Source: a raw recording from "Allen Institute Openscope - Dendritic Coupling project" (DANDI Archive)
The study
Awake, head-fixed mice, free to run on a wheel, watch visual patterns while a dual-beam two-photon mesoscope records two depths of a visual cortical area at once. The project asks whether coupling between apical dendrites and cell bodies depends on how well visual input matches predictions.

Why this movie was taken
It is one of many recordings and was not chosen for what it shows, so it may be uneventful. It has no pattern violations. Female mouse 621602 (Rbp4-Cre;Camk2a-tTA;Ai93, 161 days old), anteromedial visual area; GCaMP6f in layer 5 pyramidal neurons, brighter when calcium rises. Left: nominal depth 9 µm, aimed at apical dendrites. Right: 309 µm, aimed at cell bodies. A bright cell can ghost at the same spot in the other panel (crosstalk). Blank screen 0 to 9.9 s, then 'fixed' Gabor sequences to the end (four 0.3 s images, then 0.3 s blank, repeating every 1.5 s). Mean running speed is 0 to 2 cm/s until the last two 2.1 s bins (4 and 14 cm/s). 160 frames over 42.55 s, about 0.27 s apart, each averaging 3 raw frames; motion-corrected and denoised by the authors. Contrast is fixed but set separately per panel (gamma 0.7). Scale not recorded.

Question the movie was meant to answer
Does calcium signal in either plane change over time, with the visual stimulus or with running, and how do the two planes compare?

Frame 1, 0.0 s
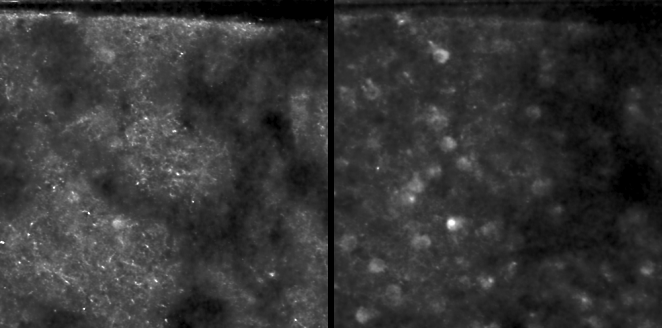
Layer 5 pyramidal neurons in the anteromedial visual area are being sampled at two levels. Each sends an apical dendrite toward the pia, where its tuft branches and collects largely feedback input, while the cell body integrates that with input nearer the soma. From other work, somatic spikes open voltage-gated calcium channels and can back-propagate into the dendrite, while NMDA spikes and dendritic calcium spikes can raise tuft calcium more independently. GCaMP6f reports these rises, decaying over a few hundred milliseconds, so this sampling should show bursts rather than single spikes. The experiment asks whether tuft and soma change together when predictable Gabor sequences replace the blank screen, or when the mouse runs.

Now the mouse is nearly still before a blank screen. The superficial plane holds a dense mesh of fine processes and bright puncta, probably tuft branches and spines with some labelled axons, interrupted by dark areas that are probably vessel shadows. Two round profiles there match deep cell bodies in position, so they are probably crosstalk. The deep plane holds scattered somata, mostly dim, some ring-like because the indicator is largely excluded from the nucleus. One compact soma is far brighter; a single frame cannot separate activity from high expression or an indicator-filled, unhealthy cell.

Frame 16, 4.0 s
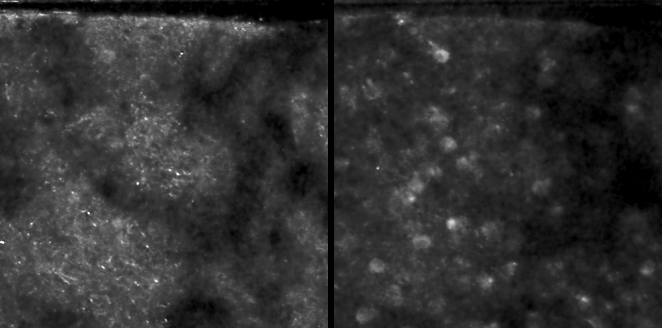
With no image on the screen and the mouse nearly still, a few layer 5 neurons and dendrites are active on their own schedules. The brightest soma loses GCaMP6f signal steadily over about 4 s, less than half of that fall by 1.3 s, as calcium is pumped out after spiking that probably began before the recording. This favours activity over a permanently indicator-filled cell as the source of its extra brightness at the start. The matching superficial profile fades with it, which strengthens the crosstalk reading: this is not tuft and soma acting together.

In the superficial plane, three separate short processes brighten together from 2.1 s, peak at 2.4 s and are nearly back to baseline by about 3 s, so they may be branches of one tuft, or axons. Two cast small matching spots into the deep plane, probably crosstalk downward. No soma rises with them, and their parent may lie outside the deep plane. A soma elsewhere does fire, but a second later: it jumps in one frame at 3.5 s and has lost most of its rise by 4.0 s, probably after a short spike burst, while a dimmer soma rises weakly beside it in time. The delay makes it unlikely that this burst and the processes were one event. The superficial mesh is about a tenth dimmer by 4.0 s, perhaps from lower background activity or a small focal shift.

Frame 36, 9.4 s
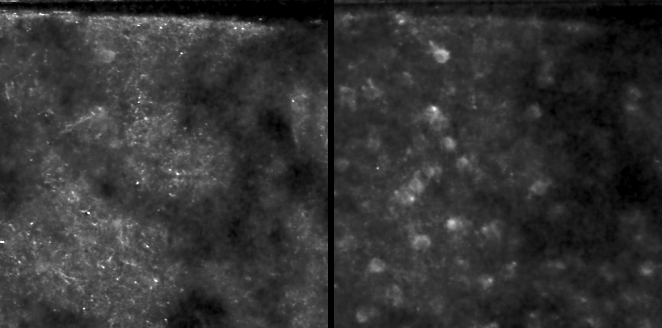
Layer 5 neurons keep firing sparsely and out of step, still before the blank screen with the mouse nearly still, so this is spontaneous activity. The dim soma that rose weakly at 3.5 s shows a larger calcium transient at 5.9 s that is largely gone by 6.7 s, as expected for a short spike burst followed by calcium clearance and GCaMP6f decay. Its neighbours do not rise with it, which argues against a global brightness change. A superficial punctum flashes in the same frame without a deep counterpart, but it stayed quiet at 3.5 s, so nothing ties it to that soma. A different soma brightens by 8.6 s, peaks sharply at 8.8 s and has lost about three quarters of its rise by 9.4 s, so one strong burst followed by clearance explains it without continued spiking. Its superficial twin rises and falls in step, as expected of crosstalk.

In the superficial plane, an oblique process gains contrast slowly from about 5 s and levels off by 7.5 s, before that soma fires. Only the end lying over the soma jumps at 8.8 s, as crosstalk would make it; the far half does not respond. A change spread over seconds is too slow for one calcium transient, so slow tissue movement or temporal smoothing by the denoising is more likely than dendritic firing. The surrounding mesh holds nearly steady, so background activity is not falling.

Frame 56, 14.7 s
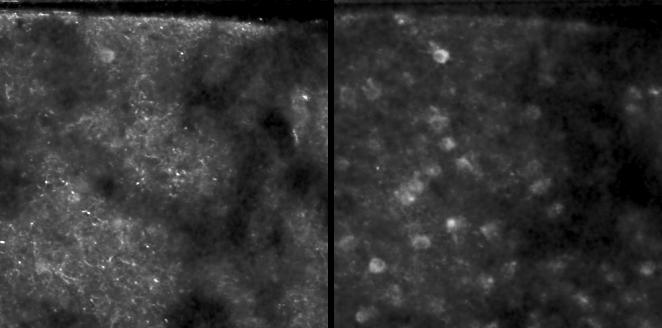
The Gabor sequences begin at 9.9 s, and the layer 5 population shows no common onset response, yet more of its cells now take turns firing: deep-plane calcium rises begin about two per second here, against fewer than one per second during the blank screen. The soma that burst at 8.8 s is fading by 10.2 s, another peaks near 11.2 s, and one almost invisible soma peaks at 11.8 s. One cell rises briefly at 12.0 s, falls back, then fires a much stronger burst that peaks at 13.1 s and has largely decayed by 13.9 s. Several somata are raised together around 11.8 to 12.0 s, which could reflect shared visual drive, but one coincidence cannot separate that from spontaneous firing. The mouse is almost still, so running is an unlikely cause; a change in arousal is not excluded.

In the superficial plane, several puncta and short processes light up with the strong burst at 12.8 to 13.1 s. The round profile matching the soma is probably crosstalk, but most of the others have no deep counterpart, so they report real dendritic or axonal calcium; the soma's smaller 12.0 s rise brought no such flare. At 14.5 to 14.7 s a thin process beside a probable vessel brightens along its length, together with a nearby spot and a compact deep structure at the field edge. One neuron engaged at both depths is possible, but crosstalk and unknown parentage leave it open.

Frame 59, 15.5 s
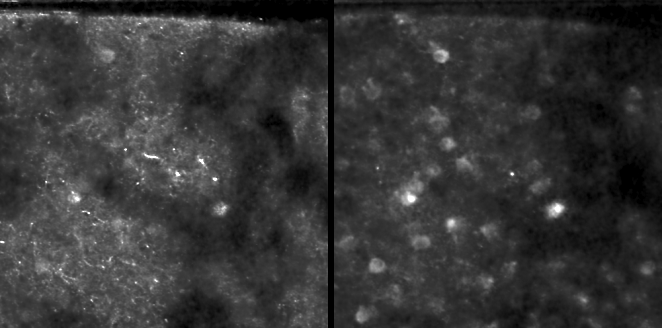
A few layer 5 neurons fire in near synchrony, and this time several superficial processes rise with them. Two separated somata, one in a cluster and one previously faint, begin brightening by 15.3 s and are far brighter by 15.5 s, as expected from spike bursts opening calcium channels. Their matching superficial profiles are probably crosstalk.

Several short processes and puncta in one superficial patch rise over the same frames. The brightest has no deep counterpart, so it is not a ghost; these could be branches of one tuft. A deep punctum beneath the patch also brightens, probably an apical trunk in cross-section, although its matching superficial spot leaves crosstalk possible. A back-propagating burst or a dendritic calcium spike could engage trunk and tuft together, but sampling cannot show which led, and neither soma is shown to be the parent.

The process beside the vessel has faded by 15.0 s, so that event was brief. This falls late in a Gabor sequence with the mouse nearly still, but one occurrence does not establish visual drive.

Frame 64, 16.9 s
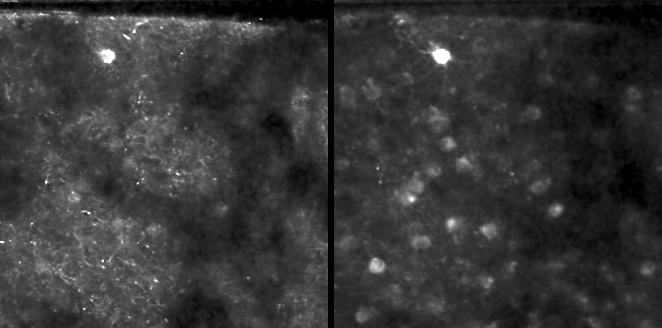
One layer 5 neuron now fires a strong burst just as the previous event dies away. Its soma keeps a dim centre and begins to rise only at 16.6 s, then by 16.9 s its GCaMP6f signal saturates the display and fine processes radiate from it, probably proximal dendrites flooded with calcium. The matching round superficial profile is probably crosstalk. Short superficial processes off to one side also light up at 16.9 s; they are far brighter than the faint deep spot that matches one of them, so they are not ghosts of deep structures. They could be this neuron's tuft, invaded by back-propagating spikes, but the parentage and order cannot be resolved.

The earlier superficial patch and the deep punctum fade together, mostly by 16.3 s, while the brighter of the two somata declines more slowly. Thin dendrites clear calcium faster because of their high surface-to-volume ratio, which modestly supports the trunk-and-tuft reading. Another soma peaks briefly near 16.6 s. The new burst again comes late in a Gabor sequence, but in a different cell, so visual drive remains unproven.

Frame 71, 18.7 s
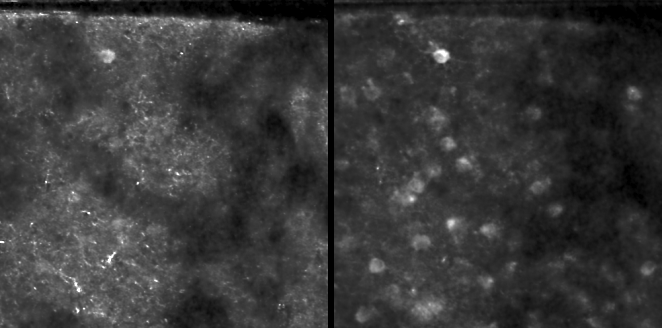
Layer 5 neurons keep taking turns firing, and a new superficial event ends the interval. The saturated soma slowly clears its calcium, its dim centre returning by 18.7 s, whereas the superficial processes lit with it are nearly gone by 17.4 s. This fits faster clearance from thin dendrites, though their parentage remains unproven. One soma peaks at 17.1 s; another rises by 17.4 s, peaks at 17.7 s and has largely decayed by 18.2 s; a third rises at 17.7 s and stays more than half raised for about 0.8 s. The second soma's superficial twin is probably crosstalk.

From 18.5 s several separate superficial branches, one of them forked, brighten together and peak at 18.7 s. A diffuse deep patch roughly beneath them rises over the same two frames, probably an out-of-focus soma or its dendrites. Their different shapes, and a deep rise larger than the superficial one directly above it, argue against simple crosstalk; one neuron engaging soma and tuft is plausible but not shown. Superficial events have now come near a sequence's end several times (12.8, 15.5, 16.9 and 18.7 s), hinting at stimulus timing, but the process at 14.5 s came during a first image and the somata peak at varied phases.

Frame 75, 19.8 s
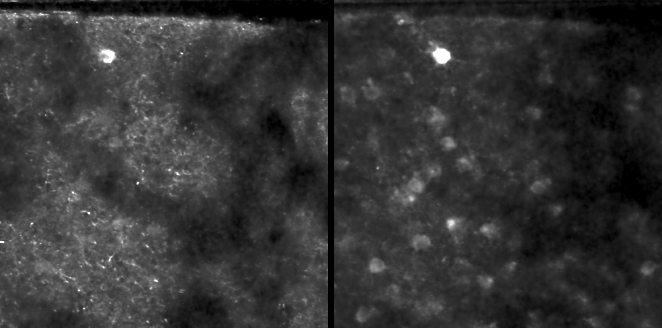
The layer 5 neuron that burst at 16.9 s fires strongly again before clearing its first calcium load. Its soma still has a dim centre at 19.0 s, starts to rise by 19.3 s, and saturates GCaMP6f at 19.5 and 19.8 s with proximal dendrites visible around it, probably as renewed spiking reopens calcium channels. The matching superficial profile brightens in step, as expected of crosstalk.

No superficial branches light up with this burst, unlike at 16.9 s. Either those earlier processes belonged to another neuron, or back-propagation does not raise visible tuft calcium every time; this weakens their assignment to this cell. The burst also falls nearer mid-sequence than the last, giving no support for fixed stimulus timing.

The superficial branches lit at 18.7 s fade mostly by 19.3 s, and the diffuse deep patch declines over the same frames, consistent with shared parentage but not proof. Another faint soma rises only at 19.0 to 19.3 s, probably after a short burst.

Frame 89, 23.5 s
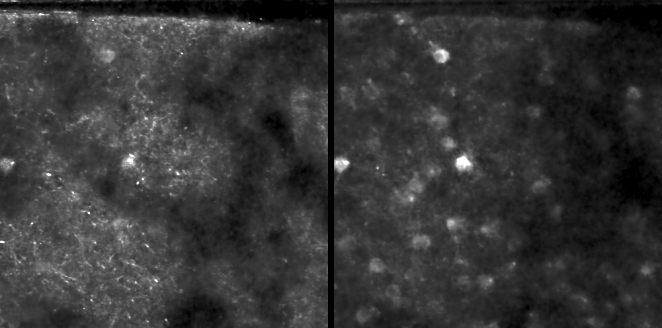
Layer 5 neurons go through a quieter spell that ends with two well-separated somata bursting nearly together. The neuron that fired twice earlier now mainly clears calcium: its dim centre is back by 20.3 s, yet its cytoplasm is still bright at 23.5 s. That is slower than GCaMP6f decay after a brief burst, so a large calcium load or some continued spiking is likely. Another soma has a short transient at 20.6 to 20.9 s.

At 21.7 s three separate superficial processes begin to brighten; they peak at 21.9 s and are gone by about 22.7 s. One deep soma rises from 21.7 s and peaks in the same frame. It has no superficial ghost and the processes have no deep ones, so both signals are real. One neuron engaged at soma and tuft would explain this, but a single coincidence does not prove it.

One of the two late bursters also had a small transient near 21.7 s, down again by 23.0 s, before its much stronger rise by 23.5 s, consistent with few and then many spikes. Another soma brightens by 23.0 s and is already fading as the pair ignites. The pair's round superficial twins are probably crosstalk. The paired rise starts in the blank and peaks at the next sequence onset, a different phase from the 15.5 and 16.9 s bursts, so stimulus locking remains unsupported.

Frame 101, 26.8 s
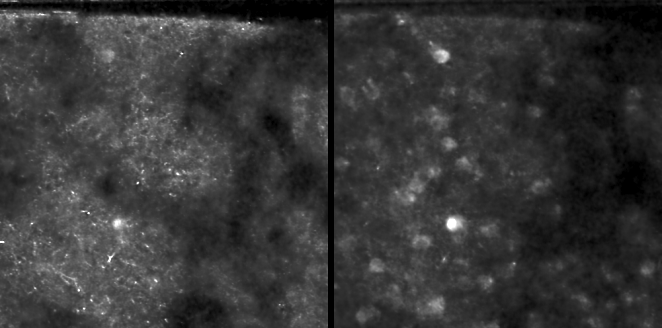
One layer 5 neuron bursts twice here, and a forked superficial branch that flares near its second burst seems to belong with a different cell. The soma saturates GCaMP6f by 24.1 s, falls by 24.6 s to a raised level that lasts through 26.2 s, then surges again by 26.5 s, probably as new spiking adds to incompletely cleared calcium. The sequence between the bursts brings no comparable rise, so every repeat does not drive it.

At 26.8 s, one frame after that surge, the fork flares together with neighbouring superficial branches. They are the same branches that lit at 18.7 s, when this soma was quiet, and the diffuse deep patch beneath them rises again in the same frame, with a brighter soma at or beside it. That makes a neuron at the patch a better candidate parent than the bursting soma. Two joint events are strong but not conclusive evidence: no process can be followed between the planes. The fork also casts a small deep spot at its own position, probably crosstalk downward.

The previous pair dims sharply by 24.1 s and is near baseline by 25.2 s, as expected of brief bursts. Another soma rises from 24.4 s and is gone by 25.2 s.

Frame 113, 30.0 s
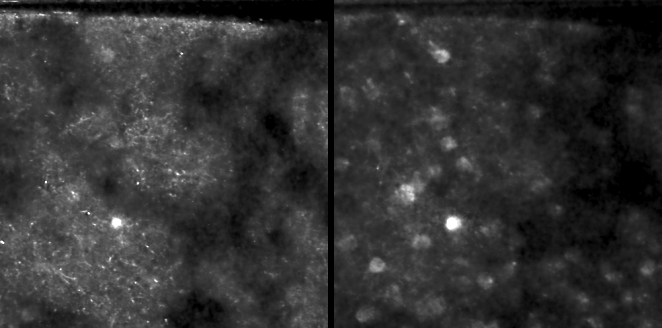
The same layer 5 neuron clears one burst and fires another, and again its soma and the forked superficial process part company. GCaMP6f in the soma peaks near 27.3 s and declines until its dim centre returns by 28.9 s, then rises at 29.4 s and is saturated again by 29.7 s, probably as renewed spiking reopens calcium channels. The fork peaks at 27.0 s, is mostly gone by 27.6 s and stays quiet through this new burst, although the soma's superficial twin flares. The fork has now missed two of this soma's three bursts, and at 18.7 s it flared without one, so it probably belongs to another cell. The deep patch beneath it also peaks at about 27.0 s and declines afterwards, more slowly, as expected if a soma there clears calcium later than its thin branches.

The soma's three bursts begin within the first two images of a sequence and are spaced two sequences apart, skipping the repeats between. That hints at stimulus-biased firing without proving it, and the mouse is nearly still.

Elsewhere, a ring-like soma peaks at 28.6 s and a neighbour at 29.4 s, each fading by more than half within about half a second, so they probably fired short bursts in turn. A clustered soma is raised together with the strong burst at 30.0 s.

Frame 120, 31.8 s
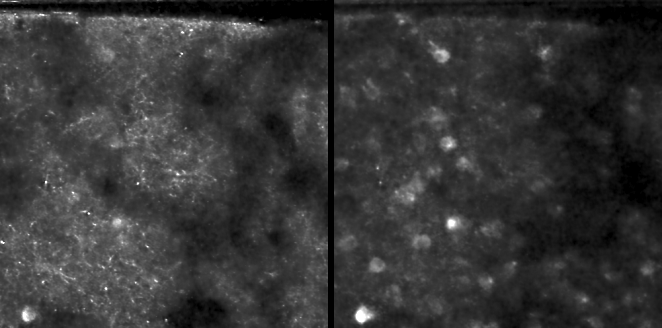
Activity passes from one layer 5 neuron to another, and this time a small superficial process flares with the new burst. A soma near the edge of the deep plane has a small transient near 30.5 s, begins to brighten again around 31.3 s and saturates GCaMP6f at 31.6 and 31.8 s, probably as a spike burst opens its calcium channels. Its round superficial twin rises in step, as expected of crosstalk. A separate short process nearby in the superficial plane peaks at 31.6 s and is already fading at 31.8 s. It lies outside the soma's footprint and has no deep counterpart, so it is not a ghost; it could be a branch of this neuron's tuft, but one coincidence leaves the parentage open.

The neuron that burst at 29.7 s stops short of another surge and clears calcium. Its soma remains display-saturated in part, but its unsaturated superficial ghost has lost about half of its rise by 31.0 s. It skips the sequence starting at 30.9 s, so any visual drive is not reliable on every repeat.

Smaller bursts are staggered: the clustered soma fades by 31.0 s, a ring-like soma peaks at 30.2 s and another soma at 30.5 s, while two others brighten at 31.8 s. With the mouse nearly still, running is an unlikely cause.

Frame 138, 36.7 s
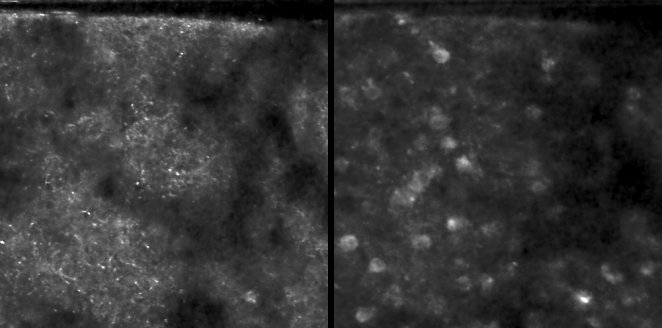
Layer 5 neurons settle into weaker, staggered firing after one more strong burst, then several raise calcium together. A soma that began to brighten at 31.8 s peaks sharply at 32.1 s, with a superficial twin that is probably crosstalk, and has lost most of its rise by 32.9 s, so calcium entry was brief. The edge neuron clears its own burst: GCaMP6f in its soma has dropped well by 32.6 s and is low by 33.5 s, with its superficial twin fading alongside, as crosstalk would. The repeatedly bursting neuron declines slowly with no comparable surge through three more sequences, weakening the earlier hint that Gabors drive it at a fixed point.

Other somata rise in turn: one near 33.5 s, and others near 34.3 s that fade over the next second or so. At 36.4 s at least four separated somata brighten within one frame, and most peak at 36.7 s, the strongest with a matching superficial ghost. The rise begins in the last image of a sequence rather than in the blank, so shared visual drive, shared internal input and chance coincidence all remain plausible; the mouse is still nearly motionless.

Superficially, short processes brighten in different places around 32.4 to 33.7 s without overlying a bright soma, so these are probably brief dendritic or axonal events of unknown parentage.

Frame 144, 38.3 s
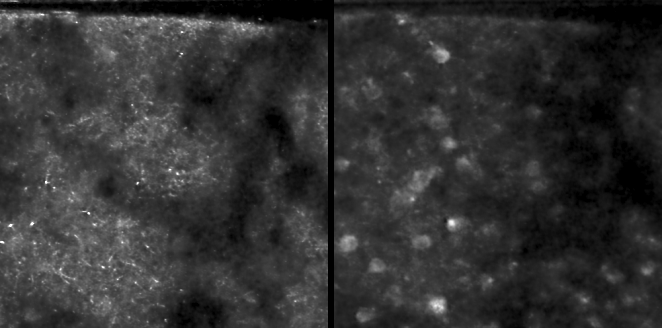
The coincident layer 5 activity breaks up into sequential bursts, and superficial processes then light up. The strongest soma at 36.7 s and its superficial ghost fade together, most of the way by 37.5 s, while two other raised somata dim by 37.2 s, as calcium clears after brief spiking. A clustered soma and a separate ring-like one rise at 36.9 s and peak at 37.2 s, around the first Gabor image. This could be shared visual drive, but earlier repeats show no consistent onset response.

From 37.7 s, one short superficial process brightens; several others follow by 38.0 s and remain bright at 38.3 s. They lack matching deep shapes, so crosstalk is unlikely; they may be branches of one tuft, or axons. A ring-like soma close beneath some of them has been raised since 37.5 s and stays up through 38.3 s, so it is a candidate parent, though it rose about half a second before them. Another deep soma starts brightening at 38.0 s and is strong by 38.3 s. It lies at or beside the deep patch that twice rose with the forked process, yet the fork stays quiet, so it is either a neighbouring cell or one that does not always recruit that branch. These superficial rises come late in a sequence, but those at 21.9, 26.8 and 31.6 s did not, so stimulus timing stays weak. They begin before the running-speed increase.

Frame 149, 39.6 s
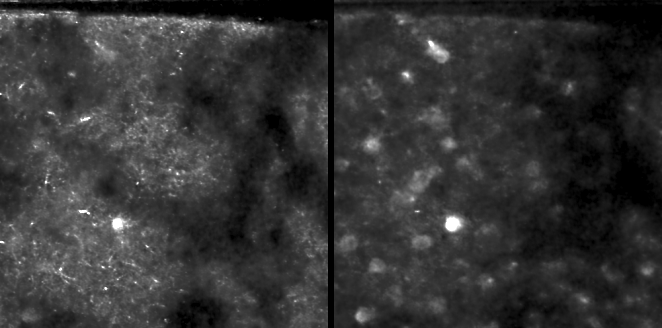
Layer 5 neurons move from one building burst to a coincident rise at both depths as running starts to pick up. The soma that lit at 38.3 s fades by 38.8 s. Another, the repeatedly bursting neuron, brightens steadily from 38.8 s until GCaMP6f saturates by 39.6 s, probably through sustained spiking; its superficial twin is probably crosstalk.

At 39.6 s several separated somata rise abruptly within one frame, as do several scattered superficial processes. At least two of those processes have no bright deep counterpart, so they report real dendritic or axonal calcium. Another casts a small matching spot into the deep plane, probably crosstalk downward. It was at baseline at 38.3 s, and the processes active then stay quiet now, so this is a different set of branches. Because many somata rise in the same frame, none can be assigned to a particular process.

This rise falls in the blank after a sequence, whereas the joint rise at 36.4 s began in the last image, so a late or offset drive is possible but not fixed in time. Running-related arousal is another candidate, though most of the population stays unchanged.

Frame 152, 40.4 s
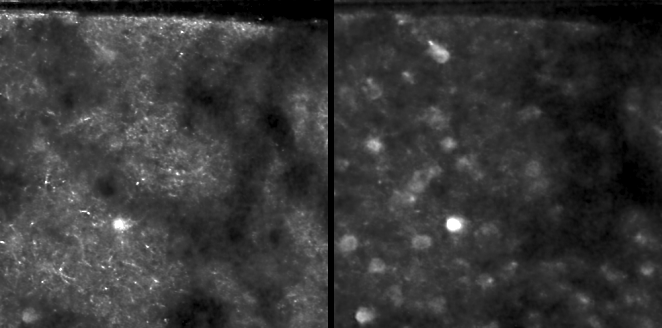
The coincident rise in layer 5 neurons and superficial processes dies away, with no wider recruitment as running begins. One ring-like soma, already rising at 39.6 s, peaks at 39.9 s with a thin proximal dendrite visible beside it, then fades over the next half second. This suggests a brief burst whose calcium reaches the nearby dendrite. Its rise began in the blank, so it is not a response to the sequence starting at 39.9 s. A compact soma and a more isolated one dim by 40.1 s.

The superficial processes hold through 39.9 s, then lose most of their signal by 40.4 s; the small deep spot fades with its superficial partner, supporting downward crosstalk. The tissue stays registered in the image plane as the mouse starts to run, so lateral motion does not explain the loss and calcium clearance is the likelier cause. The strongest soma stays saturated, masking any decline, though its superficial ghost weakens somewhat, suggesting calcium clearance has begun. Most neurons stay unchanged, so early running brings no general calcium increase at either depth.

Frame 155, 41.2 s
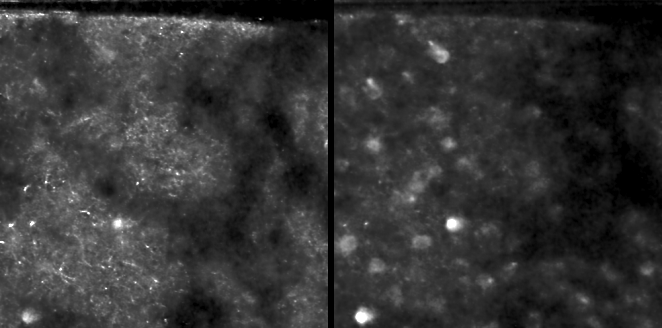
As the mouse speeds up, one layer 5 neuron fires a strong burst and a superficial process fires with it for the second time. The soma near the edge of the deep plane jumps to GCaMP6f saturation by 40.7 s and stays there through 41.2 s, probably from abrupt, sustained spiking; its round superficial twin rises in step, as expected of crosstalk. The short process that flared with this soma's 31.6 s burst flares again at 40.7 s and fades by 41.2 s. It has no deep counterpart, so it is not a ghost, and it has not flared with any other event. That makes a branch of this neuron's tuft the simplest reading, though two joint events do not trace it. A ring-like soma and the bright process at one end of it peak more modestly near 40.9 s.

Another superficial process at the field's edge flares at 40.7 s and fades by 41.2 s, and may be dendritic or axonal. At 41.2 s, in the blank, the same group of processes that lit at 38.0 s brightens again; two cast small deep spots, probably downward crosstalk, and the ring-like soma close beneath also rises, so these too may be one neuron's branches. Running now confounds the timing. The earlier saturated soma's ghost keeps weakening, supporting calcium clearance. Most somata remain steady, so running still recruits no general rise.

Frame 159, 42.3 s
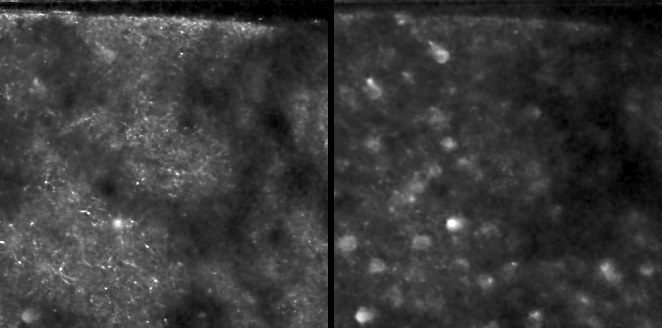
Even with the mouse running, layer 5 neurons still pass activity from cell to cell. The edge neuron's burst ends and it clears calcium: its superficial ghost drops by 41.5 s and keeps fading, and the GCaMP6f-saturated part of its soma shrinks. The short superficial processes lit at 41.2 s are still bright at 41.5 s and mostly gone by 41.7 to 42.0 s; their small deep spots fade with them, supporting downward crosstalk. The ring-like soma close beneath peaks in the same frame, 41.5 s, and declines more slowly, as a cell body clearing calcium after its thin branches would.

A faint soma in the deep plane begins to rise at 42.0 s and is strongly bright by 42.3 s, probably from a spike burst, with no obvious superficial partner beyond a faint ghost. A second soma near the border brightens over the same frames. Both rise mid to late in a sequence, with running an equal candidate.

Most cells stay steady at any moment, so neither the Gabors nor this short run drives either plane as a whole, although new calcium rises begin far more often now than during the opening blank screen. The planes share some events, and a few groups of processes have now risen more than once with the same deep cell, but crosstalk and untraced parentage leave true tuft-soma coupling unproven.

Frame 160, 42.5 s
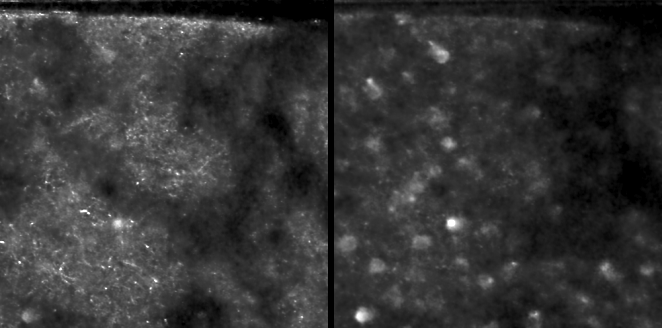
The layer 5 neuron that had just fired is already past its peak as the movie ends. Its soma is clearly dimmer at 42.5 s than at 42.3 s, while nearby somata hardly change. This fits a brief spike burst that stopped, leaving calcium to be pumped out and GCaMP6f to decay. The second soma, at the border, dims too. Neither rise was sustained while the mouse ran, and the final Gabor image brings no strong new soma on.

Two superficial processes do brighten in this last frame, neither with a bright deep counterpart, so they report dendritic or axonal calcium. One of them also flared in the joint rise at 39.6 s; it now rises while the two recent somata decline, so they are unlikely to be its source. The long-lasting bright soma is still partly saturated and its superficial ghost a little weaker, consistent with slow clearance. The recording therefore ends with staggered bursts in single cells and short processes; two bins of running are too few to separate an arousal effect from the Gabors.

